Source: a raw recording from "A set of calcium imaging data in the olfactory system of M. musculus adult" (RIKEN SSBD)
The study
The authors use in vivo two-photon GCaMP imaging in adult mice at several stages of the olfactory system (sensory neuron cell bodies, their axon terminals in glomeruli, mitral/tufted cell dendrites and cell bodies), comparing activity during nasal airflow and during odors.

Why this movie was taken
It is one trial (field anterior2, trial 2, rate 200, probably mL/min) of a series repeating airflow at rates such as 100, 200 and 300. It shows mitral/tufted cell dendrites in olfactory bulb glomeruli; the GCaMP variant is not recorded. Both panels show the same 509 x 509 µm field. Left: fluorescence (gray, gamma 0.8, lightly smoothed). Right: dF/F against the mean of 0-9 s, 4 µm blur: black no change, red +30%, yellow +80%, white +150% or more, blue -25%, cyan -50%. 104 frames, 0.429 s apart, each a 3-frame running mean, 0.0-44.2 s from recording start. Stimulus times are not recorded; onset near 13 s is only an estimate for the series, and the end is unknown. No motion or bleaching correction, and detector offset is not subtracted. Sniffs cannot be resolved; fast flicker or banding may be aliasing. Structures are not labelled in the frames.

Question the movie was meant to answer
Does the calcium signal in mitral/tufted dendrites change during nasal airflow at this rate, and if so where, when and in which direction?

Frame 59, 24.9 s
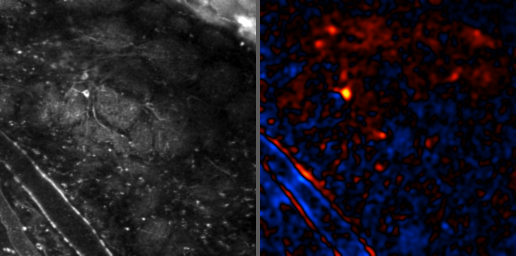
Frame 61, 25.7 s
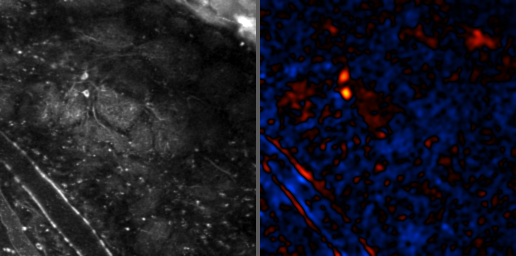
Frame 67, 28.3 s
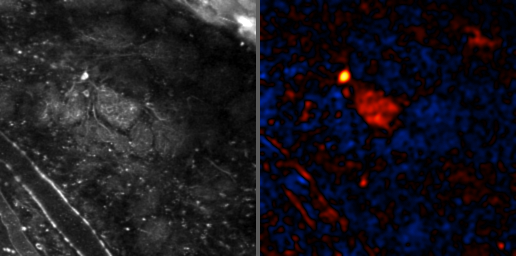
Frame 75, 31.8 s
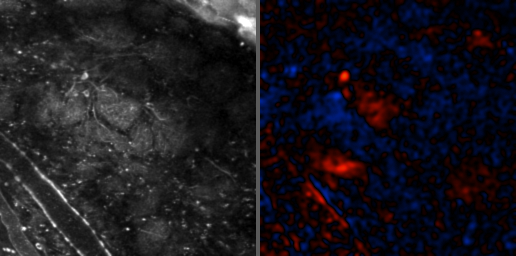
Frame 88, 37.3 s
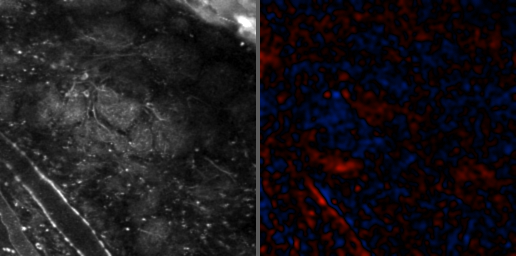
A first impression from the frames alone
One whole glomerulus mounts a delayed response seconds after airflow input collapses. Seen: the central glomerulus responds least of the large glomeruli (peak about 70%, plateau about 10-20%), returns near baseline, then rises to about 20% from 27.5 s, filling its outline while neighbours are at or below baseline, and fades by about 39 s. The notes find the same order in the other trials at this rate. The delay of about 3.5 s after the shared fall is much longer than that fall itself, so indicator decay cannot explain it. Inference: slow release from inhibition (for example GABA-B or dopamine), intrinsic external tufted cell bursting, or a late sensory rebound, perhaps a channel that reports flow cessation.

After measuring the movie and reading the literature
Central glomerulus brightens again after airflow seems to stop
In one field of one mouse's olfactory bulb, when a roughly ten-second airflow seems to end, most glomeruli go quiet within about a second, but one central glomerulus brightens seconds later in 5 of 6 trials (4 of 4 at rate 200, 1 of 1 at 300; not clearly at 100), alongside two nearby cells and two other patches.

What could not be tested comes first. No flow or breathing trace exists, all six movies fall at the same time, and no no-flow trial was available. Time-locking to flow offset, rather than onset, is therefore inferred, and no mechanism was tested.

Airflow alone can activate sensory neurons (known), and here most glomeruli jump at about 13.5 s, hold a plateau and fall together, neighbours reaching half-fall at 23.9-24.2 s. After that, the central glomerulus brightens again in 5 of 6 movies: 4 of 4 at rate 200 (0.21-0.25), 1 of 1 at 300 (0.45), and not clearly in the one at 100 (0.07; 7 of 300 null masks reach it). It survives masks drawn only from other movies. In the main movie it dips to 1% at 26.2 s, reaches 28% near 28.7 s and is half gone by 34.7 s, and the rise stops within about 8 um of its border. No comparable event occurs before flow or after 40 s. Drift is at most 0.25 pixel. The running mean blurs timing by about half a second, but cannot produce a separate rise three seconds later, and raw units show it too.

The first reader's picture needs changing. Two cell bodies and two patches also respond. Half-rise order was lower cell, upper cell, then central glomerulus or right patch, then lower-left patch in 6 of 6. But peak order is not fixed, the right patch is weak (z below 2 in two movies), and the lower cell is already bright in flow. The dip to near baseline occurs in 4 of 6 and is absent at 300. Growth with rate holds for the central glomerulus but not for the two patches.

Rebound from slow inhibition is my leading reading (about 45%). For it, late signal is negatively related to flow response (Spearman -0.34 to -0.48 over tiles), and all 4 tiles clearly suppressed in flow later rise. Against it, the central glomerulus is excited in flow and at 300 looks almost continuous, so slow sensory input (about 30%) or a breathing change (about 15%) stays open. GABA-B, dopamine and external tufted bursting are untested.

OFF responses here are known: PMC13066794 reports them in M/T glomeruli after odours, including rebound, and PMC3578271 in juxtaglomerular cells. What is left is the airflow stimulus and a delayed rise in an excited glomerulus, in one field. Iwata 2017 and Wu 2017, the most relevant papers, could not be opened, so absence from print is not established.

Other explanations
1. Late, persistent or rebound sensory-neuron input to this glomerulus, or a trace odour/humidity change from the air line. For: glomerular outline, nearly continuous at 300, larger there. Against: the dip at 200. Not excluded, about 30%.
2. Breathing or sniff change after flow. For: no breathing or anaesthesia record; PMC3610170 notes sniff bursts at odour offset. Against: half-rise spread under 1.5 s in six movies, and flow-responsive neighbours stay at or below baseline. About 15%.
3. Upper cell body drives the glomerulus. It half-rises 0.9-2.2 s earlier in 6/6; no connection visible. Compatible with any of the above.
4. Blood, focus or motion. Vessel dims in flow (-0.26 to -0.32 at 200) and is slightly bright later. Does not give a rise stopping at one border; under 5% for the central glomerulus, less secure for the lower-left patch beside the vessel.
5. Indicator decay or neighbour spill. Decay cannot rise again. A small area reads about 0 late in flow, which limits spill unless that area is itself suppressed. Under 3%.
6. Spontaneous burst. None in baselines of six movies; under 2%.
7. Display, averaging or excerpting. The 3-frame running mean and light smoothing blur timing by about half a second and could smear the lower cell into the fall, but cannot create a rise about 3 s later; baseline is fixed at 0-9 s and the rise decays back, so slow drift does not make it. Maps averaged over trials were not needed: each trial shows it alone.

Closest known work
PMC13066794 (opened, passages): nearest. Same: two-photon GCaMP6f of mouse M/T glomeruli; OFF responses anticorrelated with ON, rebound after suppression, lasting seconds; release of inhibition proposed. Differs: odours, population geometry. Left as new: the stimulus being airflow, and a reproducible delay of one excited glomerulus.
PMC3578271 (opened, passages): juxtaglomerular OFF cells whose latency follows stimulus duration. Differs: odours, synthetic dye, cells rather than M/T glomeruli.
PMC8059884 (opened, passages): glutamate signals onto M/T dendrites, some outlasting odour; no late second rise in passages read.
PMC3610170 (opened, passages): M/T imaging; sniff bursts at odour offset can give apparent responses.
PMC8578712 (opened, passages): no multi-second offset response in passages read.
PMC12506969, PMC13116878 (opened, passages): airflow effects on bulb; no delayed offset response in passages read.
PMC11908152 (opened, passages): suppressed and non-monotonic M/T glomeruli.
PMC6397952 (abstract only): M/T cells signalling concentration change.
PMC6596515 (Wu 2017, airflow patterns in bulb): could not be opened, so with Iwata 2017 the two most relevant airflow papers are unchecked.

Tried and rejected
Tested: drift and duplicate trials; same-shape null masks; masks from other trials and fully held-out masks; edge profile; spontaneous events; vessel and puncta; spill; raw-unit repeat.
Rejected: that one glomerulus alone does this; that every late structure scales with rate; that the late structures peak in one fixed order; that the glomerulus always returns to baseline first. A channel reporting flow cessation is untestable here: the fall comes at 23.9-24.2 s in all six movies.

